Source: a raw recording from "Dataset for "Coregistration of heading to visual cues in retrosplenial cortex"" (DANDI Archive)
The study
The authors image calcium activity through a cranial window in posterior dysgranular retrosplenial cortex of awake, head-fixed mice inside a round, air-floated chamber with visual cues on its wall, to ask how this cortex relates the sense of heading to visual landmarks.

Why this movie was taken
It is one of many recordings in different mice and cue layouts, not chosen for what it shows. A motor turns wall and floor around male mouse SKKS080; the wall has one black cue on a noise pattern. This is part of the first rotation block. Excitatory neurons express GCaMP6s (Emx1-Cre; brighter when calcium rises with firing). Two-photon, single field, 2.18 µm per pixel (about 785 µm across). Left: fluorescence. Right: change from each pixel's 25th percentile in the clip (dF/F, black -17.2%, white +150.1%). 150 frames, 0 to 59.6 s, each averaging 4 raw frames (0.4 s, assuming 10 frames/s; the file states about 20). Full turns end at 14.4, 29.0, 43.8 and 56.5 s. Cue position and light times are not given. Sideways motion was corrected; sudden whole-field changes can be focus shifts. The clip is an excerpt.

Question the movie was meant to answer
Does activity of individual neurons change as the chamber turns, and is any change related to heading relative to the chamber?

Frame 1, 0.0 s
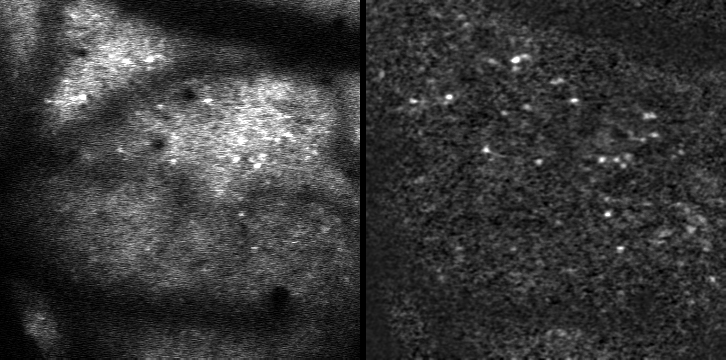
The retrosplenial cortex shown here links the sense of heading to visual landmarks. It receives visual input and head-direction signals from the anterior thalamus and elsewhere, and in other work some of its neurons fire for particular headings or landmark views. The excitatory neurons carry GCaMP6s: spikes let calcium in, the indicator brightens within a fraction of a second and dims over a second or more, so each flash is a smeared record of a burst. Because the head is fixed while wall and floor turn, the semicircular canals should report no rotation; vision, and perhaps touch and stepping, must supply the heading. A heading-related cell should fire at the same chamber angle on successive turns, about every 14 s.

At the start, the population is sparsely active. A couple of dozen scattered soma-sized spots stand above their own baseline, while most of the tissue stays near it. One cell shows calcium in both its body and a thin process, probably a dendrite. Active cells are intermingled with silent ones, several clustering in the well-labelled patch between vessels. Broad dark bands are probably surface vessels absorbing light, hiding neurons beneath rather than marking quiet cortex. One moment cannot separate heading responses from spontaneous firing, locomotion or arousal.

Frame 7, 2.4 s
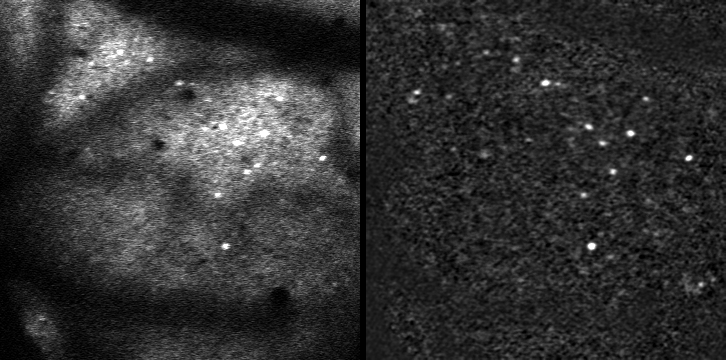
The active set of neurons turns over within about 2.4 s, as the chamber turns by roughly 75°. Most cells bright at the start, including the one with the lit process, fade toward baseline over the first second or so, as expected when bursts end and calcium is pumped out. Others then take over in a staggered order. A cell at the lower edge of the well-labelled patch brightens by 0.8 s, peaks near 1.2 s and is still strong at 2.4 s. Cells in mid-patch, beside the upper vessel and in the dimmer tissue below follow from 1.6 s, and one near the patch's outer edge peaks later still.

Vessel outlines hold still and the onsets are staggered, so separate bursts explain this better than a focus shift. The successive cells are scattered, with no wave crossing the cortex. Such a relay would fit neurons tuned to successive headings, but spontaneous firing could look the same; the test is whether these cells return at about 16–17 s.

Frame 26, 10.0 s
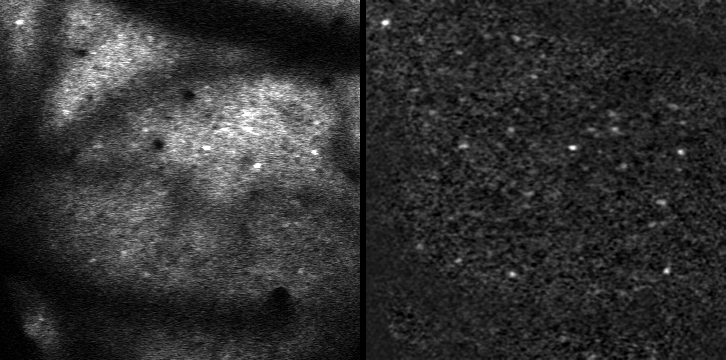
Activity first passes between small sets of neurons and then gathers into a loose group as the chamber turns through roughly another 175°, slowing markedly at about 3–6 s. The strongly active cell in the dimmer tissue weakens from 4.8 s and is near baseline by 6.0 s, while a neuron near the lower vessel is active from about 3.2 to 5.6 s. Around 4.8–6.4 s, near 25–50° chamber heading, many cells join: several in the smaller patch across the upper vessel, one at the upper edge of the main patch, some at its inner end and others in mid-patch. Most are quiet by about 8 s. This could reflect a shared view of the wall, the chamber's slow spot, arousal or similar heading preferences. A mid-patch cell peaks near 8.8 s and is still raised at 10.0 s, alongside one at the far upper corner.

One lower mid-patch neuron looks bright at both ends yet barely exceeds its own baseline now, so strong expression or steadily high calcium is likelier than a fresh burst.

The first turn is incomplete, so tuning remains untested; heading cells should return near 19–21 s and 23–25 s respectively.

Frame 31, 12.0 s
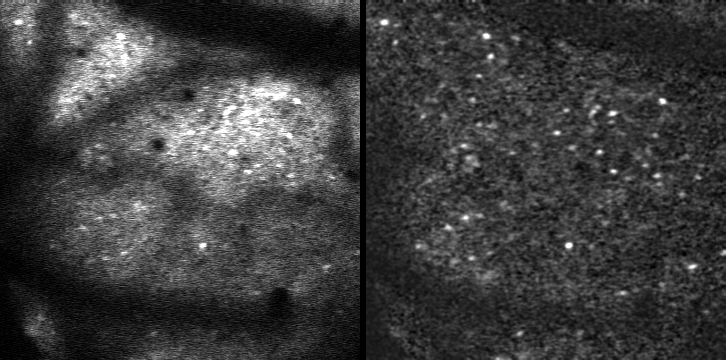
Recruitment widens over roughly 50° of rotation, ending with many neurons raised at once. The mid-patch cell active at 10.0 s fades by about 11.2 s. A neuron in the smaller patch rises at 10.4 s, dips, then brightens again by 12.0 s, while mid-patch neurons join from 10.8 s. The broadest change comes between 11.6 and 12.0 s, when cells scattered through the dimmer tissue and both patches stand out, including one lower cell that was silent 0.4 s earlier. A faint diffuse rise around some of them probably reflects neuropil, the mixed axons and dendrites of active cells.

Such breadth suggests shared drive, perhaps a visual feature, stepping or arousal, rather than one narrowly tuned group. Staggered earlier onsets favour real firing, but the steadily bright lower mid-patch cell no longer stands out, so a slight focus shift may contribute to the last step. A heading- or cue-locked surge should recur near 26–27 s.

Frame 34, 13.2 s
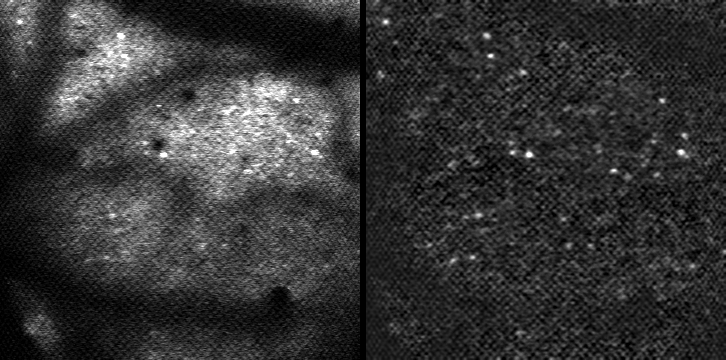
The broad surge breaks up and a smaller set of neurons takes over, so the shared drive was probably brief. Most cells raised at 12.0 s, along with the faint neuropil glow, weaken by 13.2 s. The lower cell that had appeared so abruptly stays strong to 12.4 s and then dims to about half by 13.2 s, an ordinary GCaMP6s decay after a burst. The steadily bright lower mid-patch cell remains dimmer than usual, so a slight focus shift may still accompany the surge.

New firing nonetheless looks local. Two neurons beside a dark round spot, probably a penetrating vessel, brighten together at 12.8 s, and one strengthens further while the other weakens. A cell at the patch's outer edge also rises, and in the dimmer tissue one of two neighbours fades as the other brightens. Two smaller-patch neurons stay active throughout, so not everything follows the surge. If heading-locked, the vessel-side pair should return near 27–28 s.

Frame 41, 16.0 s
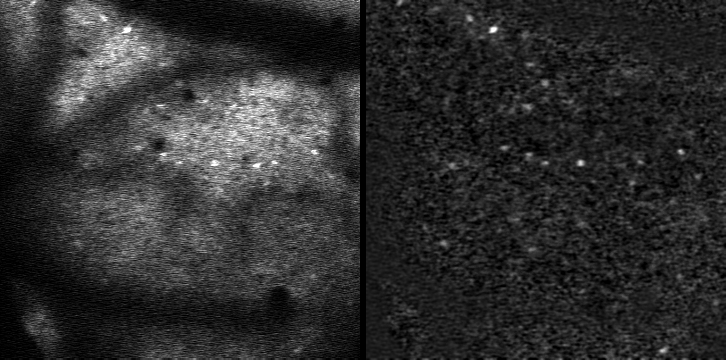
Control of the population passes to a row of neurons along the lower part of the well-labelled patch as the second turn begins, while the dimmer tissue quiets. A lower-edge cell fires by 14.0 s and fades by 15.2 s. A lower mid-patch neuron flares at 14.4 s and declines only gradually to 16.0 s, consistent with a strong or sustained burst and slow GCaMP6s decay.

The brighter vessel-side neuron dims until 14.4 s, then brightens again by 14.8–15.2 s, probably a second burst within about 50° of rotation. That argues against a single narrow heading peak, though a broad field or a repeated visual feature could explain it. The outer-edge cell stays active across the turn boundary; it lies about 20 µm from the outer-edge cell active near 2.4 s, so the two are neighbours rather than one returning neuron. The smaller patch's earlier pair fades, and a neighbour takes over from 15.6 s.

The steadily bright lower mid-patch neuron again shows little rise above its own baseline at 16.0 s. The lower-edge cell lies about 45–50 µm from the one active near 0.8 s, so it is a different neuron, and the first turn's early cells have not visibly returned.

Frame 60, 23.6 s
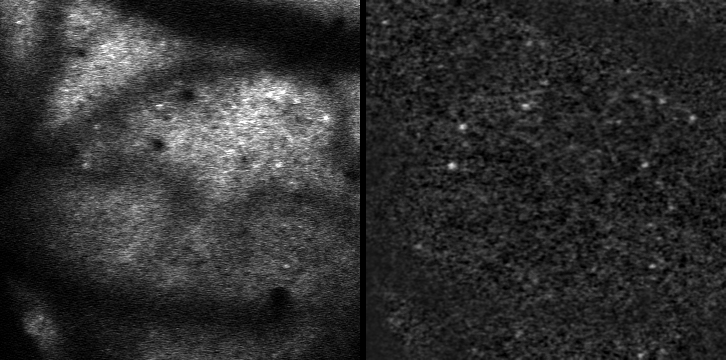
Over roughly 180° more of rotation, activity keeps moving between sparse, scattered neurons, with different decay times, and one group from the first turn comes back. A neuron beside the presumed penetrating vessel, faint at 16.0 s, is strong at 17.2–18.4 s and quiet by 20.0 s. A right-side mid-patch cell bright at 17.2 s has largely faded by 18.4 s. An upper-patch neuron is then strong at 20.0–21.2 s, weaker at 22.4 s and gone by 23.6 s. Faint lines leaving it at 20.0 s are probably dendrites carrying calcium. Two cells at the dim left margin are the clearest by 23.6 s.

The second turn gives the first evidence for heading. At 19.2–19.6 s, near 20–30° chamber heading, the upper-edge and inner-end neurons that fired at 5–6 s flare again, while a smaller-patch cell and others from that group rise weakly. The return is thinner and shorter than the first, and the chamber again slows at this angle, so a wall view, the slow spot or chance could still explain it. The mid-patch cell due at 23–25 s does not return. A neuron above the lower vessel is strong from 16.4 to 18.8 s, but it lies well over 100 µm from the first-turn cell.

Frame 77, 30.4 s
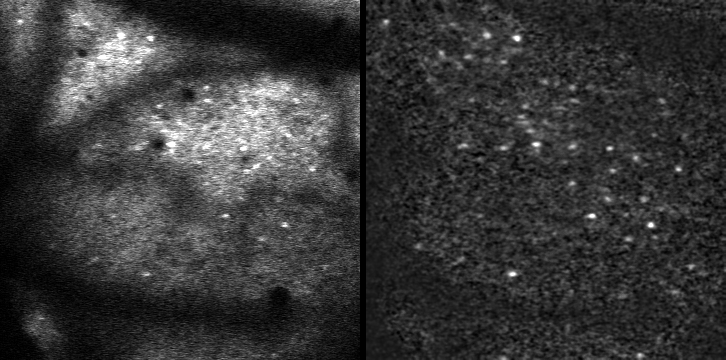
A second broad recruitment appears just after the second turn ends, following several seconds of sparse, local bursts. By 30.4 s, neurons across the main patch, the smaller patch and the dimmer tissue are raised together, with a diffuse glow in the main patch that is probably neuropil. Some cells already climb from 29.2–30.0 s, so shared drive is likelier than a focus shift alone, though a small shift cannot be excluded. Only modest recruitment appears at 26.8–27.2 s, near the predicted 26–27 s, and the larger surge comes about 18 s after the first. That timing favours arousal or movement over one chamber angle for the shared component.

Beside a dark round spot near the upper vessel, one neuron is strong from 26.8 s, a neighbour about 28 µm away has joined by 28.0 s, and both weaken by 30.4 s. These sit far from the first-turn vessel-side pair, which stays quiet at its expected 27–28 s, weakening that heading candidate. One right-side neuron in the dimmer tissue stays raised from 27.2 to 30.4 s, across the turn boundary, suggesting sustained or repeated firing.

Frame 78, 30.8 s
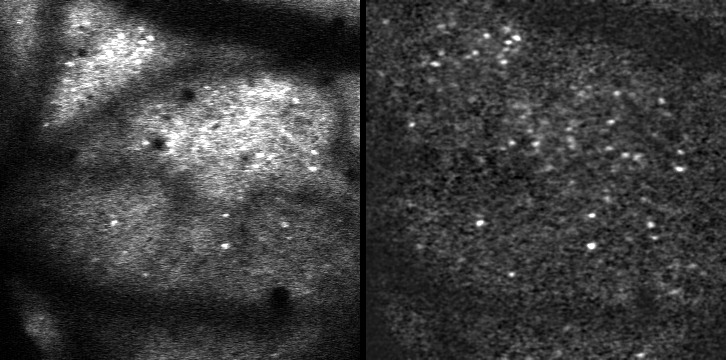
The broad recruitment continues, and its membership widens within one 0.4 s step, about 10° of rotation. Two neurons in the dimmer tissue that were near baseline at 30.4 s are now strong, and several more rise in the smaller patch, including one at its lower tip. Three earlier dimmer-tissue cells only weaken, as expected from slow GCaMP6s decay.

In the main patch, too, most neurons raised at 30.4 s weaken only partly while others join, so the change is mainly new bursts added to decaying ones. The steadily bright lower mid-patch cell dims as this happens, so a small focus shift, perhaps from movement that also raised arousal, may contribute.

An outer-edge neuron strengthens about 45–50° into this turn. It lies about 35 µm from the cell active across the previous turn boundary, which is only beginning to rise, so two neighbouring neurons are involved. If heading-locked, they should return near 45–46 s.

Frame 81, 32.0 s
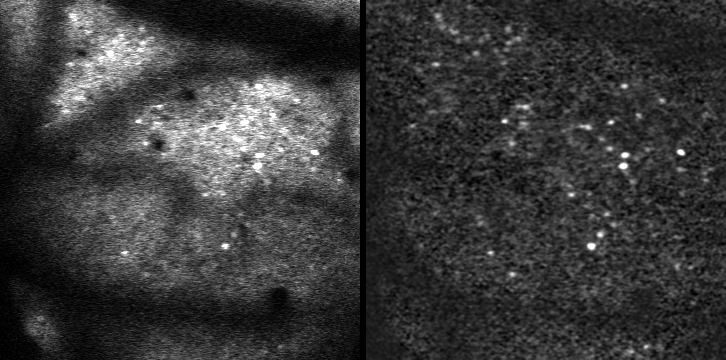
The broad recruitment ends and firing narrows to a few strong neurons over about 30° of rotation. The smaller patch's cells, still bright at 31.2 s, dim by 31.6 s and are weak by 32.0 s, while one dimmer-tissue neuron takes about as long to fade. These graded declines look like bursts ending and calcium clearing. A second dimmer-tissue neuron stays strong throughout, so it probably kept firing after the shared drive passed.

Along the lower main patch, one neuron climbs to a strong response by 31.6 s; its immediate neighbour, about 20 µm away, flares only at 32.0 s. At the outer edge, the cell strong at 30.8 s fades as another about 40 µm away peaks from 31.6 s. That second cell is the one active at 13–16 s, but it now fires at a later chamber angle, so narrow heading tuning is unlikely.

The staggered onsets could be heading-related or spontaneous. If the lower-patch pair is heading-locked, it should return near 46–47 s.

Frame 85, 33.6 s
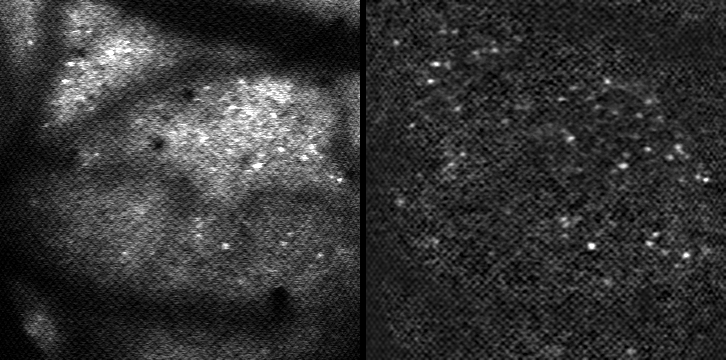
Firing moves toward the outer side of the main patch and the adjoining dimmer tissue over only about 25° of rotation, because the chamber slows here, as the left-over calcium from the broad recruitment clears. Cells near the presumed penetrating vessel weaken by 32.4 s. In the lower-patch pair, the neuron that rose first fades by 33.2 s, while the neighbour that flared at 32.0 s stays bright and weakens only slightly by 33.6 s. The pair thus hands activity from one neuron to the next. The dimmer-tissue neuron stays strong throughout, consistent with continued firing.

New activity starts in steps: a far-edge neuron at 32.4 s, an outer dimmer-tissue neuron at 32.8 s with a neighbour following, and two smaller-patch cells strengthening from 32.4 to 33.2 s. A crosshatched noise pattern comes and goes here, making the faint speckle unreliable. If heading-locked, the far-edge and outer dimmer-tissue cells should return near 47 s.

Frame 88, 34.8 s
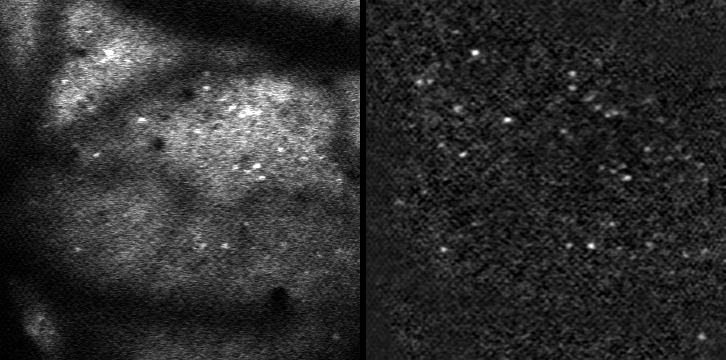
Activity leaves the outer edge and passes to other scattered neurons over only about 15° of rotation, as the chamber is still turning slowly. The outermost dimmer-tissue neuron declines from 34.0 s, its inner neighbours fade by 34.4 s, and the far-edge group dims in parallel, all at rates that fit calcium clearance.

Replacement is staggered: upper mid-patch neurons peak at 33.6–34.0 s, and a smaller-patch neuron, faint at first, is strong by 34.4 s. A cell at the main patch's inner end and one along its lower part also flare at 34.4 s, the latter as a close neighbour fades, and the upper-edge neuron is up by 34.8 s. The long-active dimmer-tissue neuron finally weakens at 34.8 s, after about 4 s and 70° of rotation, too broad for a narrow heading peak.

The smaller-patch, inner-end and upper-edge responses come from cells that fired at 5–6 s, again near 25–35° chamber heading, and some also fired at 19–20 s. A third recurrence makes chance less likely and heading, a wall view or the slow spot more so. If locked to this angle, they should return near 48–49 s.

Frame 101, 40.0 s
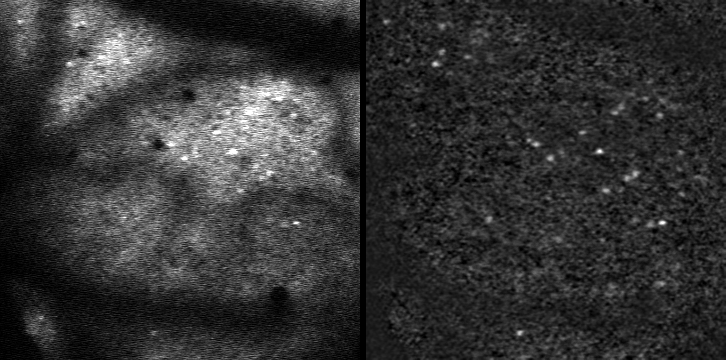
Firing falls to a brief lull and then starts again in different neurons over roughly 140° of rotation. The group that shared this angle, including the inner-end cell, the upper-edge cell and the smaller-patch neuron, fades between 35.2 and 36.4 s as others join, including an inner dimmer-tissue cell that lasts under 2 s. By 37.2–37.6 s almost all are near baseline, apart from one dimmer-tissue neuron and one beyond the lower vessel, both strong past 38.4 s. Shared drive has probably dropped while a few cells continue independently.

Recovery is staggered. Smaller-patch neurons and cells flanking the presumed penetrating vessel appear by 38.4 s, and several main-patch neurons by 40.0 s. The persistent dimmer-tissue cell gives way to a neighbour about 25 µm away.

The flanking cells are neighbours of the first-turn vessel-side pair, not the same neurons, so they say little about its tuning. The mid-patch neuron expected around 38–39 s gives no return, which removes it as a heading candidate.

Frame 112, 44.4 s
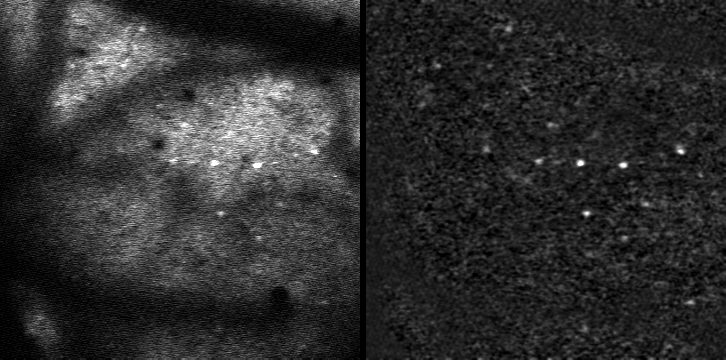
A third broad recruitment flares by 40.8 s, then gives way to a few strong neurons as the third turn ends. Four smaller-patch cells and many main-patch cells are raised at 40.8 s. They then decline in graded steps while others and a faint neuropil-like glow join at 41.2–41.6 s, and by 42.4 s most have quieted. The steadily bright lower mid-patch cell dims briefly with the flare, so a small focus shift may accompany it.

The survivors separate from the shared drive. The outer-edge neuron active at 13–16 s stays on from 41.2 to 44.4 s, again across a turn boundary. A lower-patch neuron climbs from 42.4 to 43.6 s; it is the one that flared at 32.0 s, now at a different chamber angle. Another about 90 µm away is rising by 44.0 s and strongest at 44.4 s; it is the cell that flared at 14.4 s, and so repeats near the same turn start. An inner-patch cell peaks near 43.2 s and weakens, while a dimmer-tissue cell peaks near 43.6 s and stays raised.

This surge falls within about 20° of the first one's chamber angle, so heading or cue may contribute, although the second surge came late. Another is testable near 54–55 s.

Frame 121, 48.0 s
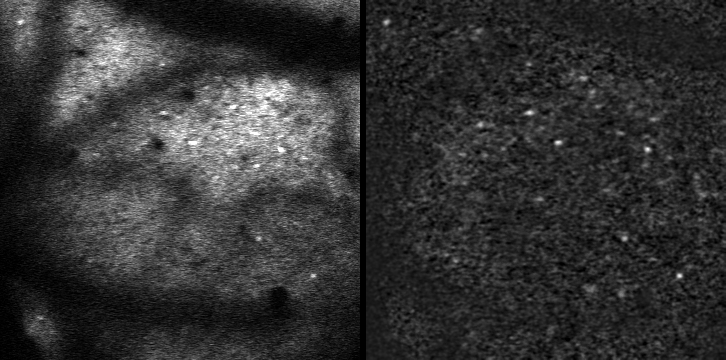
Firing spreads over the first part of the fourth turn, then thins and passes to a different set within roughly 85° of rotation. The lower-patch pair and outer-edge cell stay bright to 44.8 s, when a dimmer-tissue neuron and a smaller-patch cell join. By 45.6 s about twenty separate neurons are raised. One of the pair is dropping as a neighbour roughly 25 µm away takes over, another cell in the row is strong, and a right mid-patch neuron flares. Most fade by 46.8–47.2 s, consistent with a brief shared drive followed by calcium clearance, though one dimmer-tissue neuron lasts into 48.0 s.

One lower-patch cell also fired at the start of the second turn, which supports a heading or cue influence, but its partner, expected at 46–47 s, fired several seconds early. An outer dimmer-tissue neuron lights at 47.2 s. It lies about 45 µm from the one predicted for 47 s, yet it is the cell active at 16.4–18.8 s, at partly overlapping chamber angles. At 48.0 s several main-patch cells appear with a diffuse glow as the steadily bright cell dims, so a focus shift may contribute. The smaller patch, due at 48–49 s, is still quiet.

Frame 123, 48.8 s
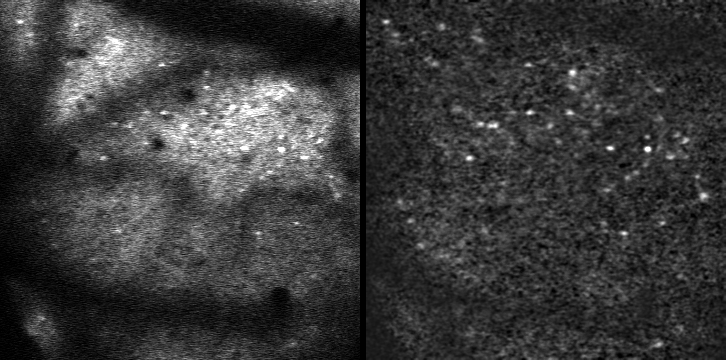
Firing widens again over roughly 20° of rotation, and part of it is a return of the group that fired at this chamber angle on earlier turns. The upper-edge main-patch neuron, active at 5–6, 19–20 and 34–35 s, rises strongly by 48.4 s, giving a response on all four turns near 25–45° heading. A close pair and other cells at the patch's inner end, also members of that group or their near neighbours, rise with it. Another inner-end cell strengthens by 48.8 s, when a lower-patch neuron flares. An outer-edge cell also climbs. Meanwhile a mid-patch neuron fades progressively, and the outer dimmer-tissue neuron declines in steps.

The group is not complete: the strongest smaller-patch cell of turns one and three stays quiet, and its patch shows mostly weak rises. The steadily bright lower mid-patch cell dims sharply and the main patch looks sharper, so a small focus shift probably accompanies the recruitment. The repeated cells still favour a link to chamber angle over random arousal, although the chamber tends to turn more slowly just before this angle, so a wall view and a mechanical cue remain hard to separate.

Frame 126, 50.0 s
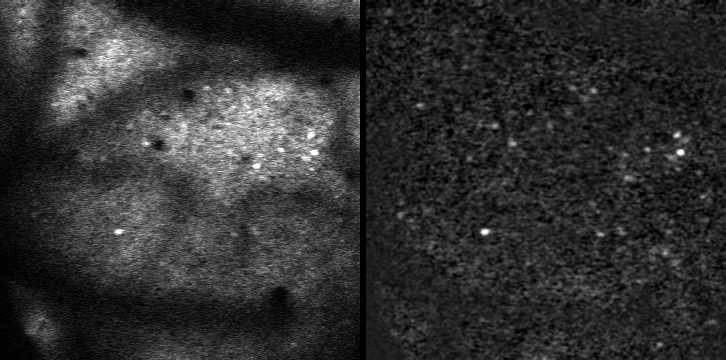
The broad recruitment contracts to a few neurons over roughly 35° of rotation. The upper-edge neuron and inner-end pair fade in steps by 49.6 s, as do the lower-patch and outer-edge cells, fitting ended bursts and calcium clearance. The other inner-end cell holds until 49.6 s, then falls by about half by 50.0 s. The steadily bright lower mid-patch cell also reappears abruptly at 49.6 s with little rise above baseline, so a small focus shift probably contributes.

New firing is local. A neuron beside the presumed penetrating vessel peaks at 49.6 s and weakens by 50.0 s; it is the flanking cell also active near 31–32 and 39 s, so it follows no single heading. Two neurons about 40 µm apart near the outer end of the main patch rise by 49.2 s and stay bright; the lower is the outer-edge cell seen around earlier turn boundaries, now at a new angle. A dimmer-tissue neuron, only faintly raised before, flares at 50.0 s.

The smaller patch gives no strong return, so its cells follow this chamber angle less reliably than the upper-edge neuron.

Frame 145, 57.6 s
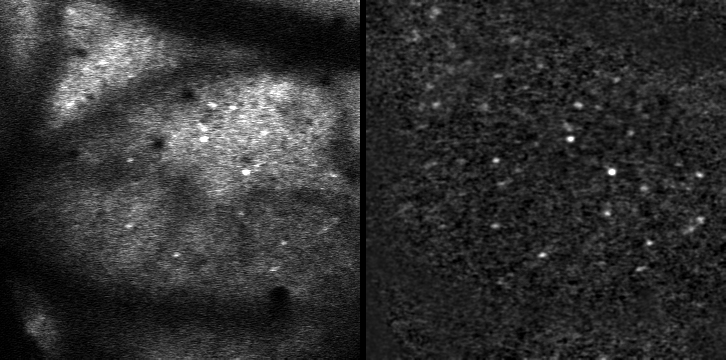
The cortex moves from a few sustained responses to a broader, scattered set as the fourth turn ends. In the outer-end pair, the lower neuron dominates until 51.2 s and the upper by 52.4–53.6 s; both are quiet by 55.2 s, when a neuron just below is active. That handover fits successive heading preferences or unrelated bursts.

The steadily bright lower mid-patch cell fires strongly in two spells, near 50.8 s and from 53.2 to 54.8 s, so strong expression alone does not explain it. A neighbour about 28 µm away then takes over from 56.4 s; it fired early in the first turn. Lower-patch firing has now appeared near every turn boundary except the second, where it came slightly later, but through different members, and some of those cells also fire in mid-turn. A heading or cue influence on this row is therefore possible but loose.

Several smaller-patch cells are active at 55.2 s, as late in turns one and three, but one had already fired at 52.4 s. The surge expected at 54–55 s shows only as moderate recruitment without obvious neuropil glow. One dimmer-tissue neuron peaks near 54.8 s, decays by 56.8 s and fires again at 57.2 s, two separate bursts.

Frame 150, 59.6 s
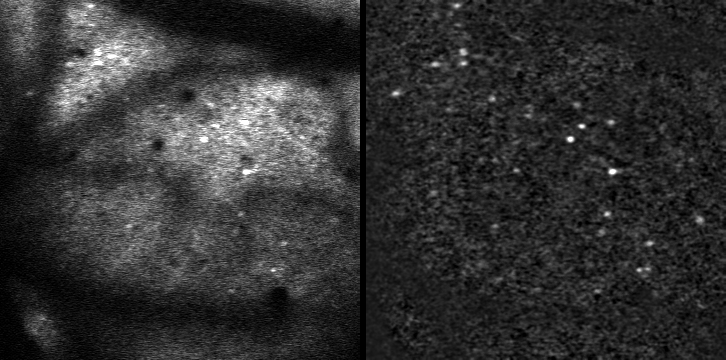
The fifth turn opens with sustained firing in two main-patch neurons while others come and go, and the smaller patch is recruited over the last 0.4–0.8 s. The lower mid-patch neuron stays strong through the last 2 s, roughly 60° of rotation. A mid-patch neuron is strong from 57.6 to 59.2 s, then weakens slightly as a neighbour about 35–40 µm away rises. A dimmer-tissue cell near the lower dark spot flares at 58.0 s and declines gradually, like one burst clearing.

At 59.2 s one smaller-patch cell brightens, and by 59.6 s several stand out. The patch's sharper texture means a small focus shift may contribute.

Individual activity clearly changes as the chamber turns. The best heading or cue candidate is the group near 25–45° chamber heading: its upper-edge neuron fired at that angle on all four turns and others on two or three. The lower-patch row around turn starts is a weaker one, since its members change. The clip ends before a fifth pass can be judged. Four turns, with the chamber slowing and the image shifting slightly near this angle, cannot fully separate tuning from movement or arousal; that needs many more turns with varied motor timing.

